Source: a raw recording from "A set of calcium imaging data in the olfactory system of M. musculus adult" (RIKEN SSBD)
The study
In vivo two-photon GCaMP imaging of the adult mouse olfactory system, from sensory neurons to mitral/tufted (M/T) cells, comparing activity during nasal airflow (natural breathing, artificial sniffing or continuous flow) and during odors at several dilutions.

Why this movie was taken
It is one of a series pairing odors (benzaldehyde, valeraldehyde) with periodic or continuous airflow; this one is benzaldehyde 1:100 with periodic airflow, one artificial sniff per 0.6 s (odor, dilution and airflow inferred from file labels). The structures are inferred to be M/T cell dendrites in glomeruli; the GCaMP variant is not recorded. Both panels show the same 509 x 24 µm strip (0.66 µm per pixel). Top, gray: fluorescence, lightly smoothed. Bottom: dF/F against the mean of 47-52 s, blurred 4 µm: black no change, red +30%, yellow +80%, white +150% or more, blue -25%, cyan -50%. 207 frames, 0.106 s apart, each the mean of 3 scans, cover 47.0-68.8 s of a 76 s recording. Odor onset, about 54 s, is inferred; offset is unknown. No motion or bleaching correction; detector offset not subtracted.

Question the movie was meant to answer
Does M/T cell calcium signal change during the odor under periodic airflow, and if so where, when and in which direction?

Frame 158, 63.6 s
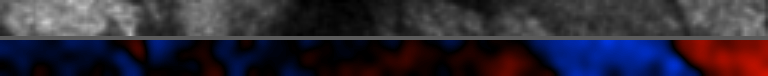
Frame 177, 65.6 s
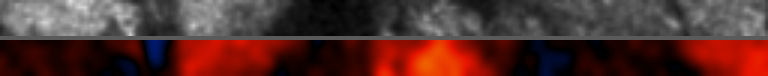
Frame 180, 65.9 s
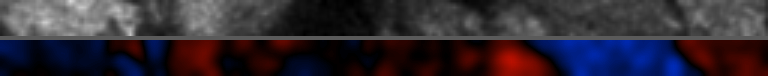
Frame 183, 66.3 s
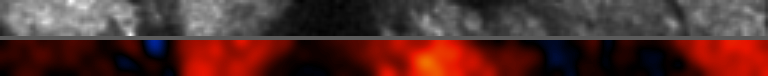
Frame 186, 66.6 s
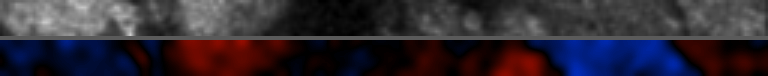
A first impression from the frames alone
Airflow alone drives the most odor-excited patch about twice as strongly after benzaldehyde, with the gain building over several sniffs. Seen: the patch falls from about +140% to about 7% below its pre-odor mean by 61.2 s. Its sniff peaks then grow: +6% (61.5 s), +17% (62.1 s), +26% (62.7 s), then +33-36% from 64.5 s. It returns near baseline between sniffs and levels off rather than fading; pre-odor peaks were about +8%. Inference: uncleared calcium would raise the troughs and decay, so each puff brings renewed input or postsynaptic gain is higher. Candidates are recovery with overshoot, disinhibition, facilitated release, and odor desorbing from mucus or tubing with each puff. Residual odor is the main mundane rival, but on its own it predicts largest peaks immediately after offset and then decline, unless receptor adaptation masks it at first.

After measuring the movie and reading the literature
Sniff-by-sniff bulb signals grow after odor ends
After a few seconds of odor, one patch of a mouse's olfactory bulb pulsed about twice as strongly with each later artificial sniff as before the odor, in all four trials with pulsed air, while three of its neighbours pulsed less; whether clean air or leftover odor drives this was not tested.

What was not tested comes first. No trial here lacks odor, nothing measures odor at the nose, and sensory terminals were not imaged in these movies. 'Airflow alone' is therefore unproven.

What is seen is solid. Before odor the tissue pulses with each artificial sniff, about every 0.598 s. After benzaldehyde, patch P dips about 10% below its pre-odor mean, then its pulses grow over about 3 s from 0.18 to 0.37 peak to peak, against 0.19 before odor, and remain 0.32-0.36. The late gain is 1.83 [1.65, 2.03]. All four periodic movies show it: 1.83, 1.83, 2.27 and 1.84. The slow build-up appears in only two, both benzaldehyde; after valeraldehyde the pulses are large at once. Troughs rise as well, so the floor is partly raised. Patches A, S and C lose amplitude in 4 of 4 movies, which excludes brightness or focus. Averaging three scans per frame cannot create it: a simulated constant sniff varies only 0.90-0.93. The blur mixes nearby patches, and the excerpt stops at 68.8 s, so the duration is unknown.

Firing history alone does not explain it. Valeraldehyde barely drove P in movie 23, yet P gained 1.84-fold, and B, strongly driven by benzaldehyde, lost amplitude. The choice of patch depends on odor: E gained about 3.3-fold after valeraldehyde in 2 of 2 trials and in 0 of 2 after benzaldehyde. E's later decline also suits leftover odorant puffed with each sniff onto recovering receptors and circuits (about 50%).

Evidence goes the other way too. Under continuous flow, in 2 of 2 benzaldehyde movies, P shows no steady rise, though the odor itself drove it strongly. The missing pulses there are expected by design; only the missing steady rise is informative, and adaptation could hide it. Relative to neighbour C, P's timing shifts during odor and returns afterwards, favouring true airflow gain (about 27%), but the result depends on the assumed sniff period and reference patch. E's late timing fits neither idea. Disinhibition is third (about 17%).

The nearest paper I opened describes OFF responses of juxtaglomerular neurons. What remains, in what I could read, is a sustained sniff-locked increase with odor-dependent choice of patch. The 2013 'odor afterimage' paper and the likely source, Iwata 2017, could not be read and may already cover it. All movies appear to come from one strip in one animal.

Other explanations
1. True increase in airflow-driven gain, about 27%. For: P's late phase nearer the airflow phase than the odor phase; no tonic rise in 2 of 2 continuous movies. Against: E gains after one odor only, and its late phase (+0.07 to +0.08 cycle) matches neither its airflow phase nor its odor phase (-0.05, -0.06).

2. Circuit rebound or disinhibition, about 17%. For: S and C lose amplitude in 4 of 4 while P gains; P gains even in movie 23, where valeraldehyde barely drove it (mean +0.17; sniff amplitude 0.117 vs 0.140 pre). Against: E gains after very strong drive.

3. Facilitation in proportion to prior drive, under 5%. Against: P gains as much or more after valeraldehyde (odor mean +0.17, +0.49) than after benzaldehyde (+1.04, +0.93); B is driven to +0.44 and +0.48 by benzaldehyde and then loses amplitude.

4. Artefact or uncleared calcium, under 2%. P dips below baseline before growing; both panels agree; the effect is local and repeats.

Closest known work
Nearest opened: PMC3578271 (passages), OFF responses of juxtaglomerular neurons after odor offset. Same: local calcium increase after offset. Differs: transient OFF responses of single juxtaglomerular cells. Left as new, within what I could read: a sustained, sniff-locked amplitude increase in a presumed M/T glomerular patch, with odor-dependent choice of patch.

PMC3761593 (Patterson, Lagier, Carleton 2013, 'Odor representations ... persist as an odor afterimage'): NOT opened, not in the open collection; title from a reference list. It may be closer than anything opened and could already contain this.

PMC4585128 (opened passages): 30-s odor reduces later odor responses for minutes, attributed to the periphery; opposite direction, tested with odor.

PMC8127944 (opened passages): mentions rebound excitation of tufted cells after inhibition; not sniff gain.

PMC7378796 (opened passages): sniff-locking of sensory, mitral and tufted cells; no odor aftereffect in those passages.

PMC6397952 (opened passages): M/T coding of concentration change and adaptation.

PMC11908152 (opened, only reference hits): title and abstract report non-monotonic M/T glomerular responses, relevant to weak residual odor.

PMC5719977 (opened passages): mitral-cell adaptation to background odor.

PMC8369031 (opened passages): adaptation review; no match in passages read.

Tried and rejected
Motion, saturation, duplicates: rejected for this movie. Continuous movies drift up to 0.9 displayed px (0.6 µm) after 60 s, too small to hide a large P rise but noted. Frame averaging and aliasing: rejected by simulation. Global gain: rejected, neighbours fall. Gain proportional to prior drive: rejected across patches and odors. Lingering calcium alone: rejected, P dips first. Phase against an extrapolated sniff clock: downgraded, since the late benzaldehyde shift changes by about 0.1 cycle across plausible periods. The reader's argument that residual odor predicts large-then-fading pulses is fair, but valeraldehyde E does show that. Amplitude ratios in continuous movies are meaningless because the pre-odor sniff signal is near zero.

